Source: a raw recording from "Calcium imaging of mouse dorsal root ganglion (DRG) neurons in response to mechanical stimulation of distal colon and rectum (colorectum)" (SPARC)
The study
The authors record DRG neurons while stimulating the attached distal colon and rectum mechanically (distension, mucosal shear) and chemically (acidic hypertonic solution, inflammatory soup), to characterise colorectal afferents and locate them in thoracolumbar and lumbosacral ganglia.

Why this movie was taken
It is one of many routine recordings, not chosen for what it shows, and may be uneventful. It films the T12 DRG of a male mouse (17.2 weeks, saline group), live ex vivo and still connected to the colorectum. VGLUT2 sensory neurons express GCaMP6f (brighter when calcium rises); widefield. The file name suggests graded distension (15 to 60 mmHg steps); onset times are not recorded. Only a small share of the neurons serve the colon. Top: fluorescence, reduced in size. Bottom: the same field, aligned, showing each spot's rise over baseline relative to its surroundings (black none, white 4%), lightly smoothed. It hides field-wide changes; movement, focus shifts or debris can light it up, and rings or crescents are probably dust. 175 frames over about 35 s (timed from this mouse's other recordings), one in 12 kept, so brief events can be missed. Scale not recorded.

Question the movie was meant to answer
Do any neurons in this ganglion change their calcium signal during the recording, and if so, where and when?

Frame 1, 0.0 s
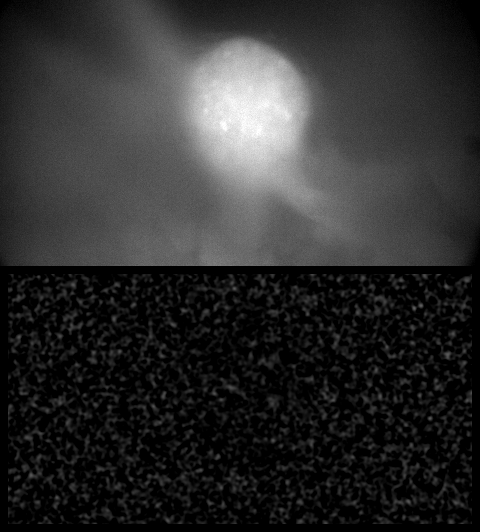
The T12 ganglion holds the cell bodies of sensory neurons whose single axon splits, one branch running to peripheral tissue and the other to the spinal cord. Here it is the bright oval body, continuous with dimmer strands at two ends that are probably its nerve and root. From other work, colorectal afferents reach thoracolumbar ganglia mainly through the splanchnic nerves. Distension stretches their endings in the gut wall, opens mechanically gated channels and triggers spikes; spikes that invade the soma open voltage-gated calcium channels, and GCaMP6f brightens within a fraction of a second, then fades as calcium is cleared. Graded pressure, if that is the stimulus here, would test which neurons respond and at what threshold. Most T12 neurons serve skin, muscle or other viscera, so only a few responders, or none, would be expected.

At the start the ganglion looks quiet. GCaMP6f glows throughout it, with several brighter spots, probably somata, in its middle. Their brightness alone does not show firing: strong expression, raised resting calcium or a position near the surface would look the same. The rise-over-baseline map shows only faint, evenly scattered noise, with no soma-sized spot standing out over the ganglion, so no neuron is detectably active yet.

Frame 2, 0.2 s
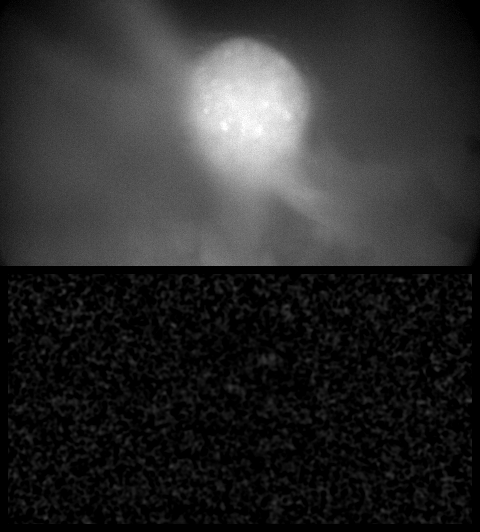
The ganglion remains essentially quiet: over this fifth of a second no neuron shows a calcium rise that clearly stands out from noise. The brighter somata in the middle of the ganglion keep their positions and do not fill in on the rise-over-baseline map, which supports reading their glow as resting GCaMP6f signal rather than a new burst of spikes.

Two faint patches are worth watching. One, roughly soma-sized, lies just to one side of the ganglion's centre and a little above the row of bright somata. The other hugs the edge of the brightest soma rather than its body, as a small tissue movement would make it do, so it is the weaker candidate. Both are barely stronger than the surrounding flicker. A neuron with slightly raised calcium could look like the first patch, since GCaMP6f brightens within this interval, but so could chance noise. If it is calcium entry, the patch should strengthen or persist over the next few frames; for now it does not count as a response.

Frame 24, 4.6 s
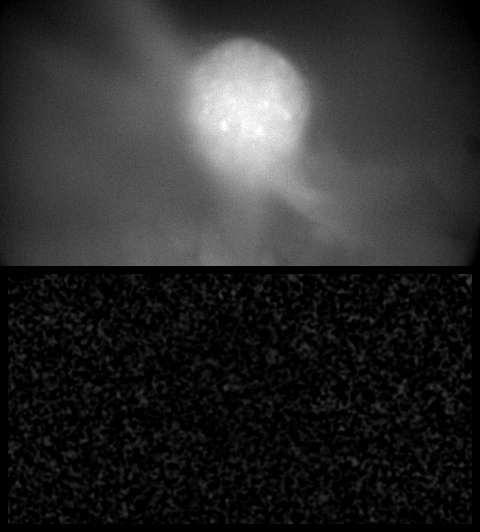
The ganglion stays quiet through 4.6 s: no neuron produces a calcium rise that builds and then decays clearly above the noise. The candidate patch beside the ganglion's centre is not a flicker, however. It is present in most frames from the start, strongest near 1.0 and 3.0 s, and averages about 1% brighter than its surroundings without growing. Chance noise would not stay in one place this long. It could be a soma whose calcium was already slightly raised when recording began, through occasional spikes or incomplete clearance of an earlier burst; a deep, blurred cell would give this small a reading.

A crescent also appears on the edge of the brightest soma, near 0.8 to 1.0 s and again near 3.2 s. Its shape and place fit slight tissue movement, not calcium filling that cell.

A sustained volley from a distension-sensitive afferent would be expected to accumulate calcium over seconds. Nothing here does that, so either no effective stimulus has arrived or no visible neuron responds to it.

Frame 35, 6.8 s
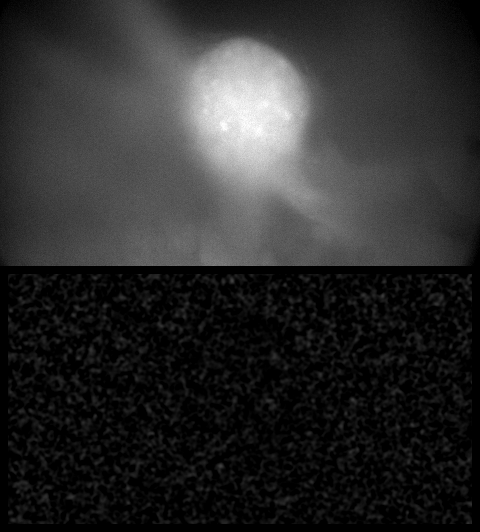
The ganglion stays quiet from 4.6 to 6.8 s, and no neuron shows a calcium rise that climbs and holds. The bright somata keep their places and remain dark in the rise-over-baseline map, so their resting GCaMP6f glow is steady.

The candidate soma beside the ganglion's centre dips towards the noise near 5.2 s, then returns in the same place between 5.8 and 6.4 s and weakens a little by 6.8 s. It stays far below the map's 4% ceiling and does not build from one appearance to the next. Calcium from closely spaced spikes should add up in a soma, so brisk firing is unlikely. Isolated spikes in a deep, blurred cell, each adding little light, remain possible. So far there is no sign of a distension-driven volley, although a neuron deep in the ganglion could respond unseen beneath the widefield haze.

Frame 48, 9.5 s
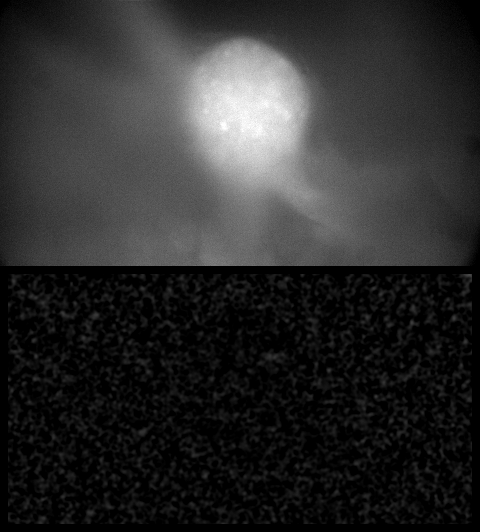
The ganglion still gives no clear response: from 6.8 to 9.5 s, no neuron shows a calcium rise that climbs above the noise and holds. The bright somata keep a steady resting GCaMP6f glow and add nothing to the rise-over-baseline map.

The candidate soma beside the ganglion's centre persists, strongest at 7.2 s, weaker by 8.2 s and slightly up again from 8.6 to 9.5 s. Its fixed place makes a real local source more likely than chance noise, but not necessarily a firing neuron. The pace of the fade would fit one or two spikes: in a similar mouse preparation, somatic GCaMP6f usually returned to baseline within 1 to 2 s, and a single spike raised it by more than 3% (PMC6513768). This patch reaches only about half that, so it would have to be a deep, blurred cell. At 9.5 s it is also stretched sideways rather than rounded, which fits slight tissue movement at least as well. With no build-up, nothing here suggests the sustained firing expected of a strongly distended colorectal afferent.

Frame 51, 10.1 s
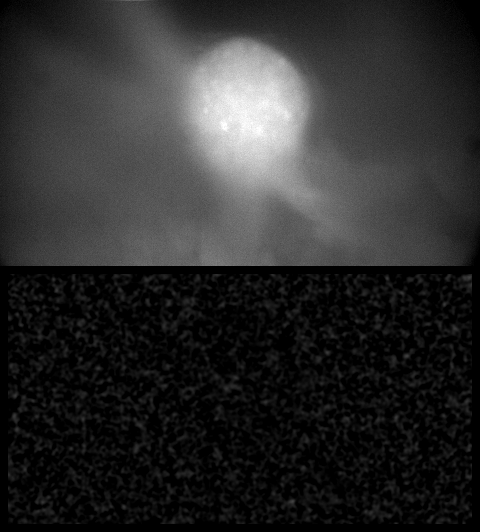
The ganglion remains without a clear response from 9.5 to 10.1 s: no neuron's calcium climbs and holds above the noise, and the bright somata keep their resting GCaMP6f glow.

The candidate soma beside the ganglion's centre weakens over the same half second but has not quite gone by 10.1 s, where it is only just above the flicker. The bright somata stay equally sharp throughout, so a focus shift is not a good explanation for the fading. A very small calcium load being cleared would fit this pace, but so would noise on a weak, steady source, since the patch has weakened and recovered before.

Nearly a third of the way through, the visible neurons still show no distension-like volley. Whether pressure has been applied yet cannot be told from the ganglion.

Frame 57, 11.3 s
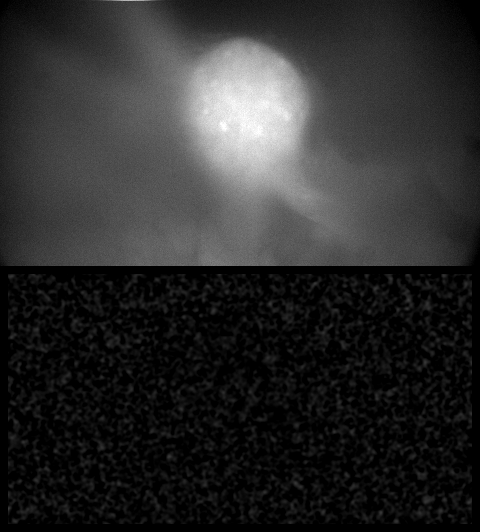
The ganglion stays silent from 10.1 to 11.3 s: no neuron shows a calcium rise above the noise, and the bright somata keep their glow and stay dark in the rise-over-baseline map, as expected if it is resting GCaMP6f signal.

The candidate soma beside the ganglion's centre sinks into the flicker from about 10.3 s and is only marginally back by 11.3 s, so it is neither firing steadily nor holding much calcium. The ganglion shifts slightly near 11.1 s without losing sharpness, after the patch had already faded, so this movement did not cause the fading. The cause stays open: a low calcium level settling, sparse spikes in a deep cell, and noise are all possible.

The map's flicker is, if anything, lower over the bright ganglion than around it, so a sustained rise of a few percent in a visible soma should stand out. Weak responses, or those of deep cells, could still be missed.

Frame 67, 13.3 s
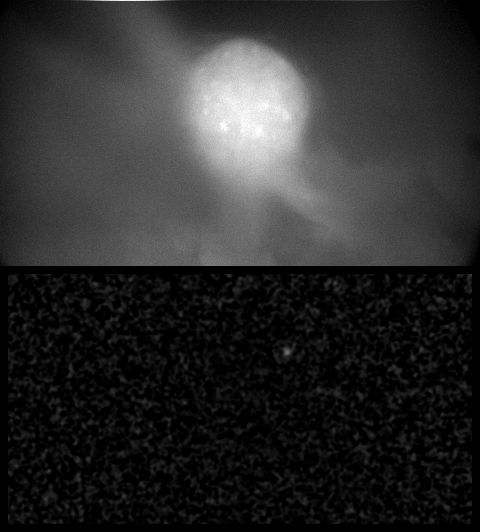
One neuron in the ganglion has probably begun to take up calcium, the first convincing candidate response in this recording. A compact, soma-sized spot, barely traceable at 12.7 s, is clear at 12.9 s and stronger at 13.3 s, toward the ganglion's margin and above the bright somata on that side. It reaches nearly 2% over baseline on the map, though haze from neighbouring GCaMP6f-filled cells probably dilutes the cell's true change. This rise over a few tenths of a second fits spikes invading the soma and opening its calcium channels, with each entry adding to calcium not yet cleared.

The bright somata neither sharpen nor light up in the map, which favours local calcium entry over a focus shift. The spot lies about two soma widths from the earlier weak candidate, so it is a different cell. Firing in just one visible cell would suit a sparse colorectal afferent, but spontaneous activity is equally possible without a stimulus time.

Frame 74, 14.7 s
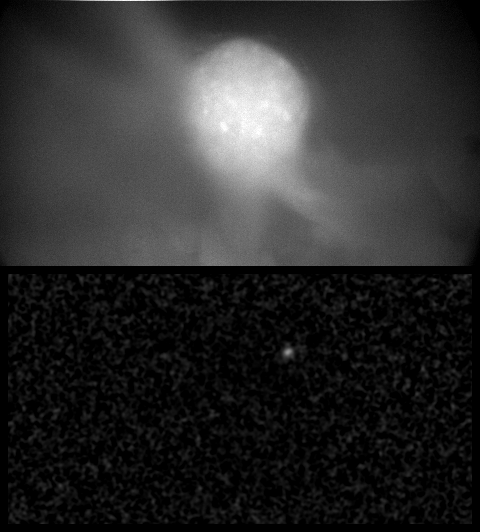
One neuron near the ganglion's margin is now convincingly active: its calcium climbs from 13.3 s to about 14.1 s, then holds roughly level through 14.7 s at a little under 2.5% over baseline on the map, or about 4% over the neighbouring tissue in the unprocessed fluorescence. The signal stays compact and fixed in one place, as expected if calcium fills a single soma. The bright somata stay equally sharp, so focus drift does not explain it.

The slowing rise probably means that calcium entry during a run of spikes has come close to balance with pumping and mitochondrial uptake. Slow clearance after a short burst could also keep the signal high this long, so the plateau does not prove continued firing. How it decays should help.

No other soma joins in, which argues against a ganglion-wide disturbance. A distension-sensitive colorectal afferent fits, but so does spontaneous firing or input from another organ.

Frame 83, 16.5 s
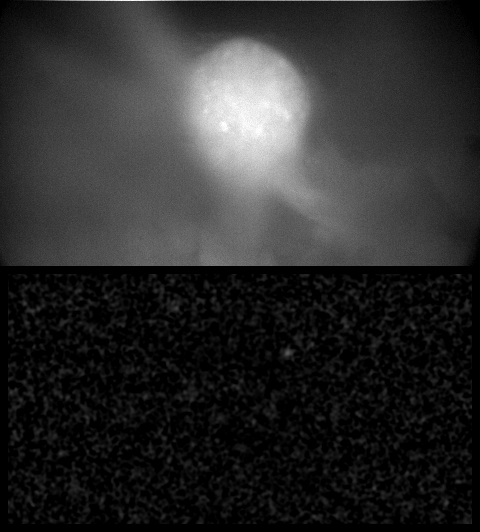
The active neuron near the ganglion's margin is now clearing its calcium faster than it takes it in. Its map signal declines from a little over 2% over baseline at 14.7 s to a little over half that at 16.5 s, still in the same place, with small wobbles but no second climb. In a similar mouse preparation, somatic GCaMP6f usually returned to baseline within 1 to 2 s of firing (PMC6513768). This cell is still well above baseline more than 2 s after its peak, so it probably keeps firing at a falling rate, although slow clearance of a large load could look the same.

A waning discharge is what an adapting afferent would give under held pressure. Among colorectal afferents, the splanchnic muscular class, whose somata lie in thoracolumbar ganglia like this one, adapts faster than the pelvic class (PMC6288476). A brief stimulus or a spontaneous burst would also fit, and the movie cannot separate them. No other soma responds.

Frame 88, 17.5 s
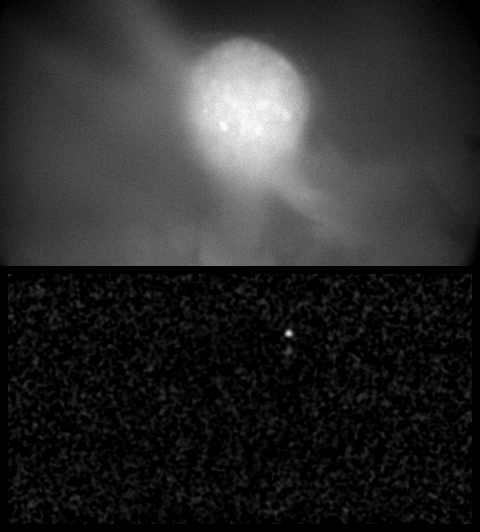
A second neuron has begun to take up calcium, about two soma widths from the first and also near the ganglion's margin. Its signal is barely detectable at 16.7 s, clear at 16.9 s, and climbs in every later frame to roughly 3.5% over baseline at 17.5 s, without levelling off. This stepwise climb suggests repeated spikes, each adding calcium before the last is cleared. Its compact, sharp signal may mean that it lies nearer the focal plane than the first cell.

The first neuron still glows at about 1%, its decline now nearly stalled, so slow clearance or a few residual spikes probably remain. Both cells are lit at once in separate places, which rules out one cell shifting position.

The second onset comes about 4 s after the first. A higher-threshold afferent recruited by rising pressure would fit, but so would independent spontaneous firing. Coupling between neighbouring DRG somata, known from other work mainly after injury or inflammation, seems less likely after such a delay.

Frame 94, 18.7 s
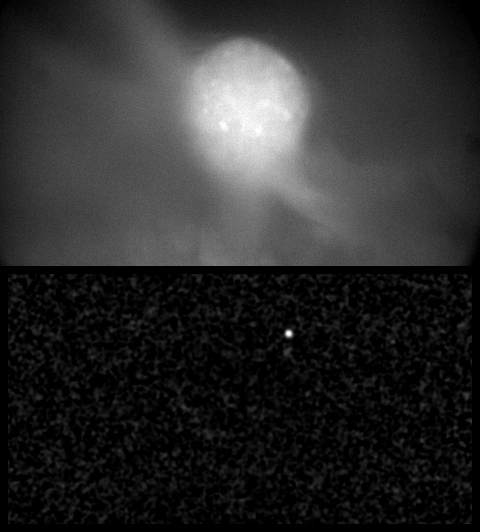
The second neuron keeps loading calcium and is now the strongest responder in the recording. Its signal climbs from about 3.5% over baseline at 17.5 s to the map's 4% ceiling by about 18.1 s, then stays there through 18.7 s, still compact and fixed in place. The unprocessed fluorescence, which is not clipped, rises to about 9% over the neighbouring tissue by 18.3 s and then flattens. Calcium entry has therefore matched or outpaced clearance for roughly 2 s since onset, which suggests a train of spikes rather than one or two, now close to balance with removal.

The first neuron is weaker but not spent. It dips to about 0.7% on the map near 18.1 s, then recovers to about 1% by 18.7 s, well above the flicker and despite its brighter neighbour. Its calcium is therefore no longer falling, so a few residual spikes are more likely than leftover calcium alone.

The two cells are not following one shared time course. Afferents with different thresholds or adaptation could behave this way, as could independent spontaneous firing. No third soma joins in.

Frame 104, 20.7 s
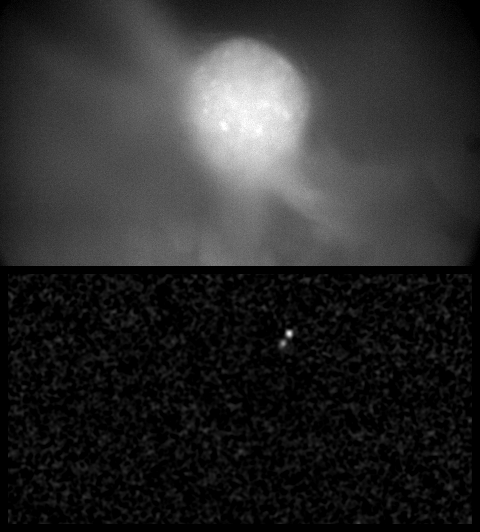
A third neuron has begun to take up calcium, between one and two soma widths from the second. Its signal is faint at 20.1 to 20.3 s and exceeds 2% over baseline by 20.7 s, a rise fast enough for a run of spikes. It is not the first neuron shifting: that cell lies farther from the second, held at about 1% until 19.9 s and only then fell towards the noise, and the second has not moved.

The second neuron stays at the map's ceiling until about 20.1 s and then dips. In the unclipped fluorescence it loses nearly a third of its signal, from about 10% to 7% over the neighbouring tissue, within a second. The ganglion does not shift or blur during this second and the dip remains when the new cell is excluded from the comparison, so a pause or slowing of firing is the likeliest reason.

The onsets, near 12.9, 16.7 and 20.3 s, are spaced at similar intervals. Stepwise recruitment by rising pressure could do this, but three onsets could also align by chance. The third cell lies between the other two, so the activity is not a simple wave passing from soma to soma.

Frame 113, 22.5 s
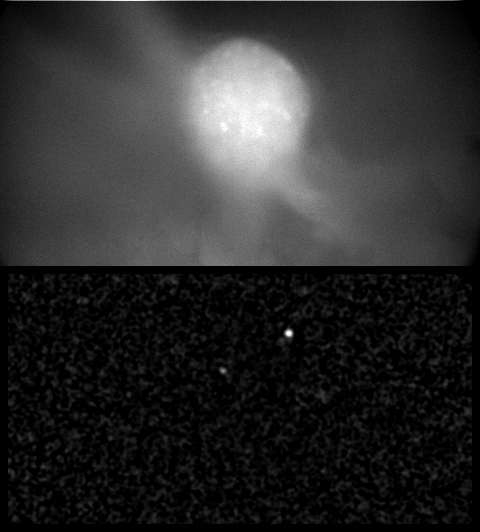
A fourth neuron has begun to take up calcium, across the ganglion from the other responders. Its compact, soma-sized signal is already faint at 20.9 s and present in every later frame, reaching nearly 2% over baseline by 21.9 to 22.5 s. This slower, smaller rise could mean sparse firing or a cell blurred by overlying tissue. The distance makes direct coupling to the other cells unlikely; shared input or independent firing fits better.

The second neuron returns to the map's ceiling by about 21.3 s, and its unclipped fluorescence climbs back from about 7% to more than 9% over the neighbouring tissue by 22.5 s. A fall followed by a renewed climb suggests that its spiking slowed briefly and then picked up again.

The third cell fires a second time: its signal falls to under half by 21.3 s, returns to about 2% by 21.9 s, then weakens again. The ganglion holds still and stays sharp through both pulses, so movement is a poor explanation. Each pulse fades by about half within half a second, which suits two very brief bursts, since GCaMP6f in similar somata usually returns to baseline within 1 to 2 s (PMC6513768).

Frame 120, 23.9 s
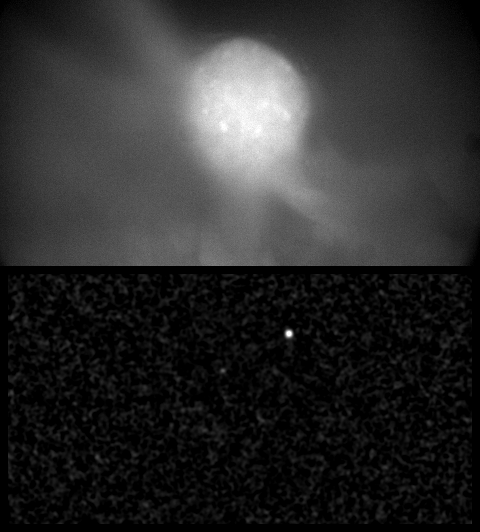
The second neuron still holds its calcium high while the fourth weakens. The second cell stays at the map's 4% ceiling, compact and fixed in place, about 7 s after its onset. Its unclipped fluorescence is not decaying under that ceiling: it stays near 9% over the neighbouring tissue and edges up towards 10% by 23.9 s. Since similar somata usually clear GCaMP6f signals within 1 to 2 s of firing (PMC6513768), continued spiking is the likely reason it stays high.

The fourth neuron stays near 2% until about 23.5 s, then drops to about 1.3% by 23.9 s. This fits fewer spikes with calcium removal gaining. The bright somata remain sharp, so lost focus is unlikely, although the ganglion shifts very slightly sideways at 23.9 s and could exaggerate the drop.

The third cell is now hard to separate from noise, so sustained firing there is unlikely. With no new cell joining, activity has narrowed to one strong responder. A slowly adapting distension afferent would fit, as would a long spontaneous discharge.

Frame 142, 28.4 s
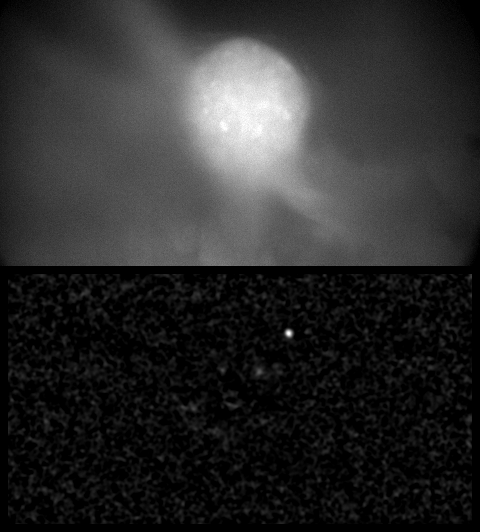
The second neuron still holds high calcium nearly 12 s after its onset, but clearance is starting to gain. Its unclipped fluorescence stays near 10% over the neighbouring tissue until about 25.7 s, sits near 8.5% from 26.4 s and reaches about 8% by 28.4 s, when only the centre of its spot is still at the map's 4% ceiling. The bright somata stay sharp, so slower or adapting firing fits better than a focus shift.

The fourth neuron brightens again to nearly 2% by 24.7 to 24.9 s, so its dip at 23.9 s was not the start of a steady clearance; a few further spikes, or the small shift then, could explain it. It then fades to about 1% by 27.0 s and holds there through 28.4 s, above the noise, so some calcium entry probably continues.

A broad, weak patch near the ganglion's centre, about 0.7 to 1%, lasts from about 24.3 to 27.8 s; it could be a deeper soma. From 28.0 s a tighter, soma-sized spot brightens about one soma width to the side, reaching 1.3% at 28.4 s, and may be a fifth neuron starting to take up calcium. Streaks and a crescent beside the bright somata point to slight tissue movement, so both readings stay provisional.

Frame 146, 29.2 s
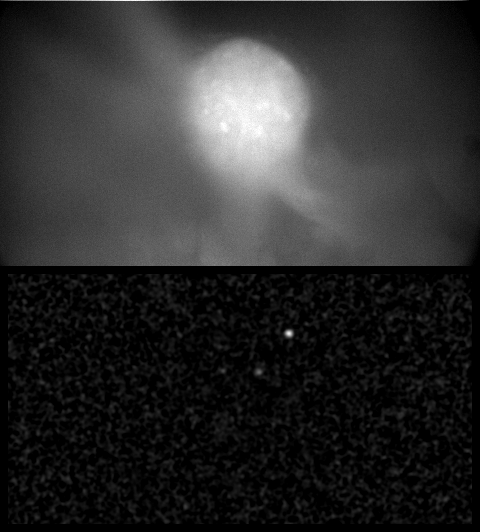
The second neuron is now clearing calcium faster than it admits it, about 12.5 s after its onset. Its centre reaches about 3.8% over baseline on the map at 28.4 s and 3.5% by 29.2 s, and its unclipped fluorescence falls below 7% over the neighbouring tissue. The bright somata stay equally sharp, so lost focus does not explain the dip. Slowing discharge would fit; the still gradual decline suggests that some spikes continue.

A fifth neuron near the ganglion's centre is taking up calcium: its soma-sized spot is present in every frame, peaks near 1.9% at 28.8 s and is about 1.5% at 29.2 s, while the streaks and crescent beside the bright somata fade by 29.0 s. Its rise over less than a second and its compact shape favour a short run of spikes over movement. It lies about two soma widths from the early weak candidate, so it is not the same cell. The fourth neuron holds about 1%, with no clear sign yet of renewed firing.

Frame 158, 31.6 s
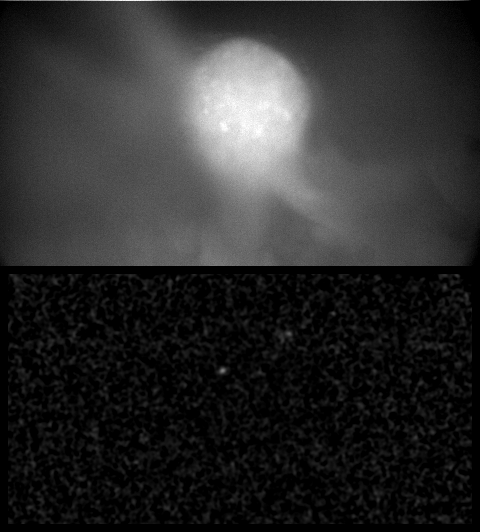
The second neuron has probably all but stopped firing and is clearing its calcium. Its signal falls from about 3.5% over baseline at 29.2 s to half by 30.4 s, then more slowly to roughly 1.4% by 31.6 s, as expected when pumps and mitochondria remove calcium with little new entry. The gradual decline has given way to brisk clearance, at a pace close to the 1 to 2 s return seen in similar somata (PMC6513768). A cell that clears this fast could hardly have stayed bright for about 11 s without repeated spikes.

The fourth neuron takes up calcium again from about 29.4 s, rising from about 1% to nearly 2%, which fits renewed spiking. The bright somata stay similarly sharp, and the two cells change in opposite directions, so a shared focus shift is unlikely. The fifth cell holds near 1.5% until 30.0 s, falls to about half of that by 30.6 s and is close to the noise by 31.6 s.

Falling pressure could silence the second neuron, but would not simply explain the fourth's return; independent firing remains plausible.

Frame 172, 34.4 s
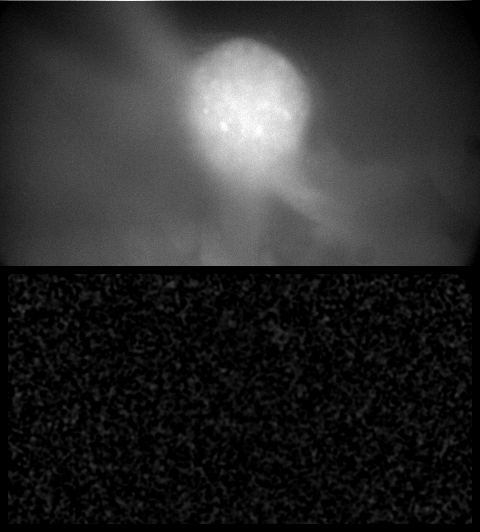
The ganglion falls back towards baseline as its last two active neurons lose their calcium signal. The second neuron continues the clearance begun after 29.2 s: its spot drops from about 1.4% over baseline to near the noise by 32.6 s, and only a diffuse, flickering patch remains there at 34.4 s, probably residual calcium.

The fourth neuron outlasts it, staying near 1.5 to 2% until about 33.6 s, then falling to about 1% at 34.2 s and a faint trace at 34.4 s. The ganglion neither shifts nor blurs, and a fall by half within a second is as fast as somatic GCaMP6f is known to clear after spikes (PMC6513768), so its firing has probably stopped.

Taken together, the recording shows two strong responders, the first and second neurons, and three weaker ones: the fourth, active twice, the third, with two brief pulses, and the fifth, with one. So few active cells with such different timing would suit sparse colorectal afferents, but without pressure times, spontaneous firing remains possible.

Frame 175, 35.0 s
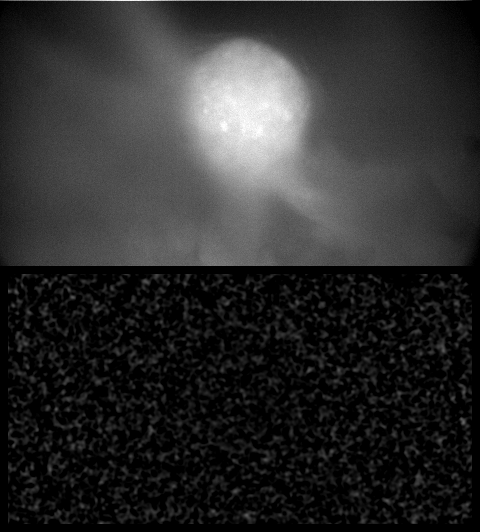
The ganglion ends the recording close to rest, with no neuron showing a clear calcium rise on the map. The second neuron's diffuse residue is faintly visible at 34.6 s, weaker at 34.8 s and lost by 35.0 s. The flicker is stronger at 35.0 s, but equally so outside the ganglion, so it is noise rather than cells firing. In the unprocessed fluorescence, averaged over the last second, the second and fourth neurons still sit slightly under 1% above their resting level, about a tenth and a third of their peaks, so a little calcium probably remains to be cleared. The first neuron is fully back at its resting level. The fourth neuron does not brighten again, which supports its firing having stopped.

The bright somata stay lit while the responders go dark, so resting GCaMP6f brightness did not mark the active cells. The near-complete return also shows that the responders could clear their calcium load. Whether they serve the colon would need pressure times or repeated distensions giving the same responses.

